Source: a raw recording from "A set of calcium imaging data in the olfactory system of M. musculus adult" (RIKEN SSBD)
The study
In vivo two-photon GCaMP imaging in adult mice at several stages of the olfactory system, comparing activity during different nasal airflows (natural breathing, artificial sniffing, continuous flow) and during odors at several dilutions.

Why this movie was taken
It is one of a series pairing valeraldehyde or benzaldehyde with periodic or continuous airflow. Here: valeraldehyde 1:100, periodic airflow, one artificial sniff per 0.6 s (odor, dilution and airflow inferred from labels, sniff period also from the series' signals). The signal is thought to come from mitral/tufted cell dendrites in glomeruli (inferred); GCaMP variant not recorded. Both panels show the same 509 x 24 µm strip, 0.66 µm per pixel, enlarged 3x. Top: fluorescence, brighter when calcium rises. Bottom: dF/F against the 47-52 s mean, blurred 4 µm: black no change, red +30%, yellow +80%, white +150% or more, blue -25%, cyan -50%. 207 frames, 0.106 s apart, each the mean of 3 scans, cover 47.0-68.8 s of a 76 s recording. Stimulus times are not recorded; odor onset near 54 s is inferred from other trials' signals. Detector offset was not subtracted; motion and bleaching are uncorrected.

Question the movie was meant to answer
Does calcium signal along the strip change with the artificial sniffs or the odor, and if so where, when and in which direction?

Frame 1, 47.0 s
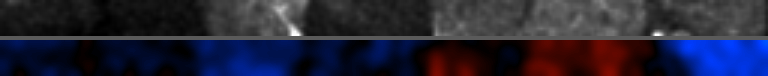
The strip crosses several glomeruli of the mouse olfactory bulb, the neuropil balls where axons of sensory neurons expressing one odorant receptor converge onto mitral and tufted cell dendrites. Air drawn over the epithelium excites the sensory neurons through odorants and, in other work, partly through mechanical sensitivity to airflow. Their glutamate release depolarises the dendrites, while periglomerular and short-axon cells inhibit within and between glomeruli. GCaMP, probably in the mitral/tufted dendrites, reports the resulting calcium. The experiment asks how valeraldehyde changes a bulb already paced by an artificial sniff every 0.6 s.

At 47.0 s, about 7 s before the inferred odor onset, the glomeruli are not at a common resting level. Sharp-edged domains of differing baseline fluorescence suggest neighbouring glomeruli with different indicator content or resting calcium; a bright oblique process in one is probably a dendrite. Of two adjoining domains right of centre, the right one sits about 10% above its pre-odor mean and the left one barely above. The far-right domain lies more than 20% below its own mean, and the bright left-centre one about 10% below. Such patchwise differences fit glomeruli caught at different phases of the sniff cycle, but slow spontaneous drift or motion could look the same in one frame.

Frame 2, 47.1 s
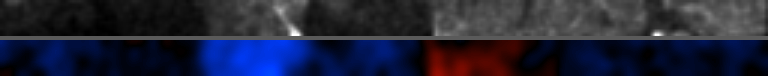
Neighbouring glomeruli change calcium in opposite directions within a tenth of a second, too fast for slow drift or bleaching. The far-right glomerulus recovers from more than 20% below its mean to nearly baseline, probably as sniff-driven sensory input begins to depolarise its mitral/tufted dendrites. Meanwhile, the bright left-centre glomerulus sinks to about 20% below, and the right-hand member of the raised pair falls from about 10% above to slightly below its mean. Its left-hand neighbour stays elevated by somewhat less than 10%, so the two probably belong to different glomeruli, with separate receptor input and timing.

The changes stop at domain borders while the oblique process and sharp glomerular edges hold their place, which argues against sideways motion but not movement in depth. The falls probably reflect calcium clearance after an earlier sniff, perhaps hastened by inhibition, though they are quick for many GCaMPs. Sniff locking still needs repeats at 0.6 s.

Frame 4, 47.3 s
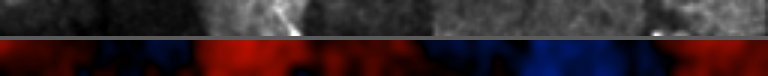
The glomeruli rise in sequence, as expected if a single sniff recruits them at different latencies. The far-right glomerulus leads, climbing from just below its mean to roughly 25% above by 47.2 s and already easing by 47.3 s. The left-centre glomerulus lags by about a tenth of a second: it goes from about 20% below its mean, through baseline, to about 20% above, and may still be rising. The dimmer domain to its right and the far-left end turn weakly positive with it.

The adjoining pair runs the other way, its left member slipping from above its mean to slightly below while the right member sinks to a little under 10% below. Their sensory input probably arrives at another phase, or lateral inhibition suppresses them.

The lag could reflect receptor sensitivity, epithelial position or local inhibition. Opposite changes across fixed borders make one shared movement in depth a less likely cause, though 0.6 s periodicity remains untested.

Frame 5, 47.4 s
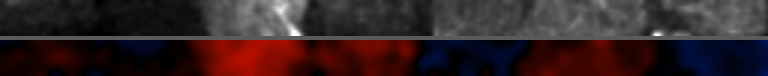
The right member of the adjoining pair now takes its turn, swinging from somewhat less than 10% below its mean to about as far above it as the far-right glomerulus drops from above its mean to slightly below. The left-centre glomerulus holds at about 20% above, and the dimmer domain beside it becomes more evenly positive. Calcium thus rises in the order far-right, left-centre, right pair member, spread over roughly 0.2-0.3 s.

The pair member was high at 47.0 s and lowest near 47.2-47.3 s, so its upturn favours late-phase sensory drive over the sustained lateral inhibition offered earlier, though brief inhibition could still shape its trough. Its left neighbour stays weakly below its mean, again behaving as a separate unit.

The far-right fall probably combines waning receptor input with calcium clearance, perhaps sharpened by periglomerular inhibition. Fine structure there keeps its place while dimming, arguing against sideways motion. A full 0.6 s cycle has not yet passed.

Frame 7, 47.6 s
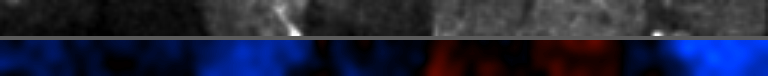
The glomeruli empty of calcium in the same order they filled, and after one sniff period the strip returns to much the pattern it had at 47.0 s. The far-right glomerulus falls steadily to about 25% below its mean, and the left-centre one drops from about 20% above, through near baseline, to about 15% below, with its dimmer neighbour turning weakly negative. The right pair member peaks last, at about 10% above its mean at 47.5 s, then begins to ease, while its left neighbour turns weakly positive, again late.

This first recurrence at about 0.6 s supports sniff locking, although the right pair member is less elevated than before and one cycle cannot establish it. Because the reference mean spans several sniffs, values below it probably mark troughs between bursts of receptor input rather than inhibition below true rest. Waning glutamate release and calcium clearance would suffice; feedback inhibition from periglomerular cells may hasten the decline.

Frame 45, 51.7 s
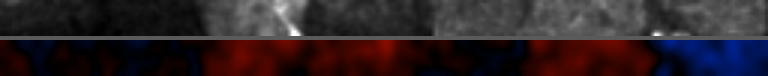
The glomeruli are still cycling at the sniff rate about 4 s later, which makes sniff locking much firmer than the single recurrence did. The left-centre glomerulus peaks at 50.9 s and again at 51.5-51.6 s, about 20% above its mean, with a trough near 51.3 s between. The far-right one still leads, swinging from more than 20% below its mean at 51.2 s to above it within a tenth of a second, then peaking at 51.4 s. The right pair member follows at about 51.7 s. Swings remain similar in size, so these sniffs show no clear adaptation or build-up. In trials on the same strip with continuous airflow, this 0.6 s rhythm is nearly absent, so the air pulses, not heartbeat or the animal's own breathing, drive it.

The left pair member tends to peak near the far-right trough. Its rise to about 14% at 51.2 s follows that phase but is several times its usual 2-5%, so it may be partly a spontaneous event.

Repeated glomerulus-specific timing suggests receptor input arriving at different latencies, with local inhibition probably shaping it. The far-left domain follows faintly, by about 5%, and the dimmest one, immediately left of the left-centre glomerulus, barely at all, though unsubtracted offset understates their changes.

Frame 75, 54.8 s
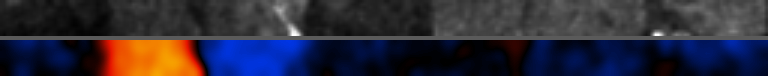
A formerly almost silent glomerulus now responds strongly, probably because its odorant receptor binds valeraldehyde. The dim domain immediately left of the bright left-centre glomerulus stays near its mean through 54.7 s, then jumps to roughly 55% above it by 54.8 s, a lower bound given the unsubtracted offset. The rise fills about 55 µm and stops at both borders, fitting dendrites sharing one glomerulus's receptor input. Its timing, just as the far-right glomerulus recovers from its trough, suggests that an early phase of a new sniff delivered the odor, though whether it repeats is not yet known.

The left-centre glomerulus is about 20% below its mean, but it was at least as low at 54.3 s and peaked at 54.5 s, so this is its usual trough rather than evidence of lateral inhibition. The far-right one also keeps cycling. The adjoining pair shows only weak swings; its right member lacks its usual late peak, but its peaks already varied from about 4 to 13% between sniffs, so one missed peak need not mean inhibition.

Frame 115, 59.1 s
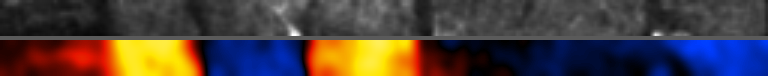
Valeraldehyde has recruited four glomeruli in a patchy set, and sniffing modulates their raised calcium without emptying the strongest. After the first responder at 54.8 s, the formerly dim glomerulus right of the left-centre one and the far-left domain rise at 54.9 s. Both strong responders exceed 150% above their means on each sniff, and their troughs settle from 120-135% to roughly 75-100%, so input wanes somewhat or inhibition builds. The far-left domain instead grows over the first sniffs, from about 40% to 60% at peak, with troughs near 15%. Calcium or GCaMP decay too slow to finish in 0.6 s probably helps hold the troughs up.

The left-centre glomerulus is odor-excited too: its peaks double to just over 40% on the first two odor sniffs, then decline to about 27% by 58.7 s as its troughs sink from above its mean to about 15% below. The rise is as large at its centre as near its edges, so spillover from its neighbours is not the main cause. Adapting receptor input fits, since glutamate input to other bulb glomeruli often adapts across sniffs (PMC8059884).

The far-right glomerulus peaks normally at 54.9 s, but from the next sniff its peaks fall from over 25% to between about 7% below and 7% above its mean, with troughs only slightly deeper. Valeraldehyde thus mainly cuts its sniff-driven rise, through inhibition or reduced receptor input. The left pair member sits 5-10% low; the right one keeps its weak rhythm.

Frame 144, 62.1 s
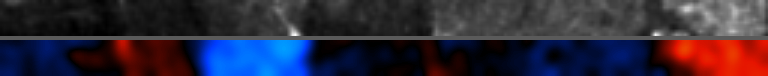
Valeraldehyde's drive ends after the sniff that peaks near 60.4-60.5 s: the next one, near 61.0 s, no longer excites the strong responders, and their calcium decays. The first responder falls with a time constant of about 0.4 s and keeps roughly 10% of extra signal at 62.1 s, with little sniff modulation, suggesting slow calcium or GCaMP clearance more than odor still arriving with each sniff. The glomerulus right of the left-centre one has returned close to its pre-odor mean, and the far-left domain lies slightly below.

The far-right glomerulus is released as soon as the odor goes. It peaks at about 26% on that first odor-free sniff and 31-35% on the next ones, from troughs about 20% below its mean, so bleaching does not explain its low peaks during odor; reversible inhibition or reduced input fits better. The right pair member keeps its late peak of about 10%, 0.3 s after the far-right one.

The left-centre glomerulus, still peaking above 20% on the last odor sniffs, drops within two sniffs to a range from about 30% below to near its mean. This fall at odor offset suggests after-inhibition or adapted receptor input. It recurs in a repeat trial and even under continuous airflow, so drift, bleaching or lost stray light are unlikely causes.

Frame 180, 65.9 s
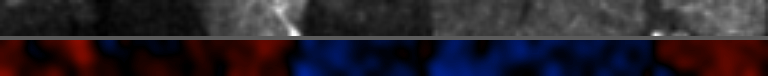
The glomeruli have mostly settled back into a sniff-paced rhythm, about 11 s after valeraldehyde probably arrived, though not every amplitude is restored. The left-centre glomerulus now swings from slightly under 30% below its mean to about 6% above, higher than at 62.1 s but still well short of its pre-odor peaks near 20%. Such partial recovery favours fading after-inhibition or receptor adaptation over steady drift or bleaching. The far-right glomerulus again leads it by about a tenth of a second, peaking at 32-37%, so sniff-driven input and its order survived the odor.

The first responder's residual signal decays to near its mean by about 64.6 s, which fits slow calcium or GCaMP clearance better than a lasting baseline shift; one brief rise of about 13% at 65.3 s interrupts it. The other strong odor responder sits at or slightly below its mean.

The right pair member's late peaks vary from about 12% at 62.6 s to barely detectable near 65.4 s. They varied almost as much before odor, so this need not be a trace of valeraldehyde; variable receptor input would explain it.

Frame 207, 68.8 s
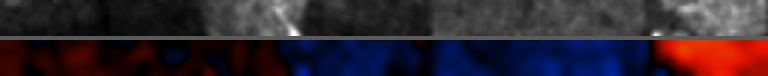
The glomeruli complete another ordered sniff cycle about 14 s after the inferred odor onset, so valeraldehyde altered the relay's activity without lastingly disrupting its timing. The far-right glomerulus peaks at 68.2 s, roughly 35% above its mean. The left-centre one follows a tenth of a second later, the right pair member near 68.5 s at about 7%, and its left neighbour around 68.6-68.7 s at about 4%, as the far-right one reaches its trough and refills from about 20% below. The same order held before odor.

The first responder stays near its mean, with small sniff-timed rises below 10%, and the other strong responder is mostly at or slightly below it, so their odor-driven calcium has cleared.

The left-centre glomerulus keeps recovering: its peaks climb from about 6% at 65.9 s to 11-12% from 67.1 s on, and its troughs ease slightly to 26-28% below. Its swing is now nearly as large as before odor, but the whole range still sits somewhat low. This slow return fits fading after-inhibition or receptor adaptation better than bleaching or a depth shift, and the far-right glomerulus's strong peaks argue against uniform signal loss.

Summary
In these glomeruli, sensory axons sharing a receptor excite mitral/tufted dendrites, whose calcium GCaMP probably reports. From 47.0 to 54.7 s, several glomeruli cycle with each 0.6 s sniff, each at its own phase: far-right first, left-centre about 0.1 s later, the right and then left pair members about 0.3 and 0.4 s later. The far-left domain cycles faintly, and the dim domain left of the left-centre glomerulus is nearly silent.

At 54.8 s, valeraldehyde probably reaches the epithelium. That dim glomerulus jumps first, followed at 54.9 s by the one right of the left-centre glomerulus and the far-left domain, and at 55.0 s by the left-centre one. The two strong responders exceed 150% on each of ten odor sniffs. Their troughs decline over the first few sniffs and then hold near 75-100%. Their fluorescence peaks, which are not saturated, fall by about a tenth in the first responder and a quarter in the other. The left-centre peaks double to just over 40%, then adapt to about 22%. The far-right peaks are cut from over 25% to near its mean from the second odor sniff on.

The odor drive ends after about 60.5 s. The first responder decays with a time constant near 0.4 s, to about 10% at 62.1 s and baseline by about 64.6 s. The far-right glomerulus recovers on the first odor-free sniff, while the left-centre one drops and recovers slowly, with peaks of 11-12% by 67-68 s. The sniff order persists throughout.

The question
Yes for sniffs, and largely for odor. Sniff-locked rises and falls appear before odor in the far-right, left-centre and paired glomeruli, weakly at far left. They are nearly absent before odor in trials on the same strip with continuous airflow, so the air pulses drive them. From 54.8 to about 60.9 s, calcium rises strongly in both dim neighbours of the left-centre glomerulus, to about 60% at far left, and initially in the left-centre glomerulus itself, always modulated by each sniff. The far-right glomerulus is lowered from 55.5 to 60.8 s, mainly by losing its sniff-driven peaks; the left-centre one falls below its pre-odor range once odor ends. A repeat valeraldehyde trial shows the same rises and falls.

The causes of the decreases remain open: stimulus times are inferred, there is no blank trial, offset is unsubtracted and motion uncorrected, although sideways drift is well under 1 µm.

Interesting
1. The strongest odor responders are among those least driven by sniffed air, but the two properties are not exclusive: the left-centre and far-left glomeruli do both. The cycling ones may be airflow-sensitive or detect background odorants; in other work airflow excites sensory axons in about half of glomeruli (PMC13116878). Test with filtered air at varied flow rates and *Cnga2*-deficient mice, imaging sensory axons too.

2. Glomeruli keep a timing order across sniffs, before, during and after odor. Receptor position, receptor sensitivity or local inhibition could set it. I am confident of the order, much less of its cause. Test by recording nasal pressure, imaging faster, reversing flow and blocking GABA receptors locally.

3. Two glomeruli decrease in different ways. The far-right one loses its sniff-driven rise only while odor is present; under continuous airflow, without a sniff rhythm to remove, it shows no comparable fall. The left-centre one is excited, adapts, then undershoots after odor, also under continuous airflow, which makes bleaching or a depth shift unlikely. Lateral inhibition could explain the first, but suppressed calcium in mitral/tufted cells elsewhere nearly always came with reduced glutamate input (PMC8059884), so weaker receptor drive is at least as plausible. Adapted receptor input or after-inhibition could explain the second. Test with blank trials, imaging of sensory axons or glutamate release, and local GABA block.

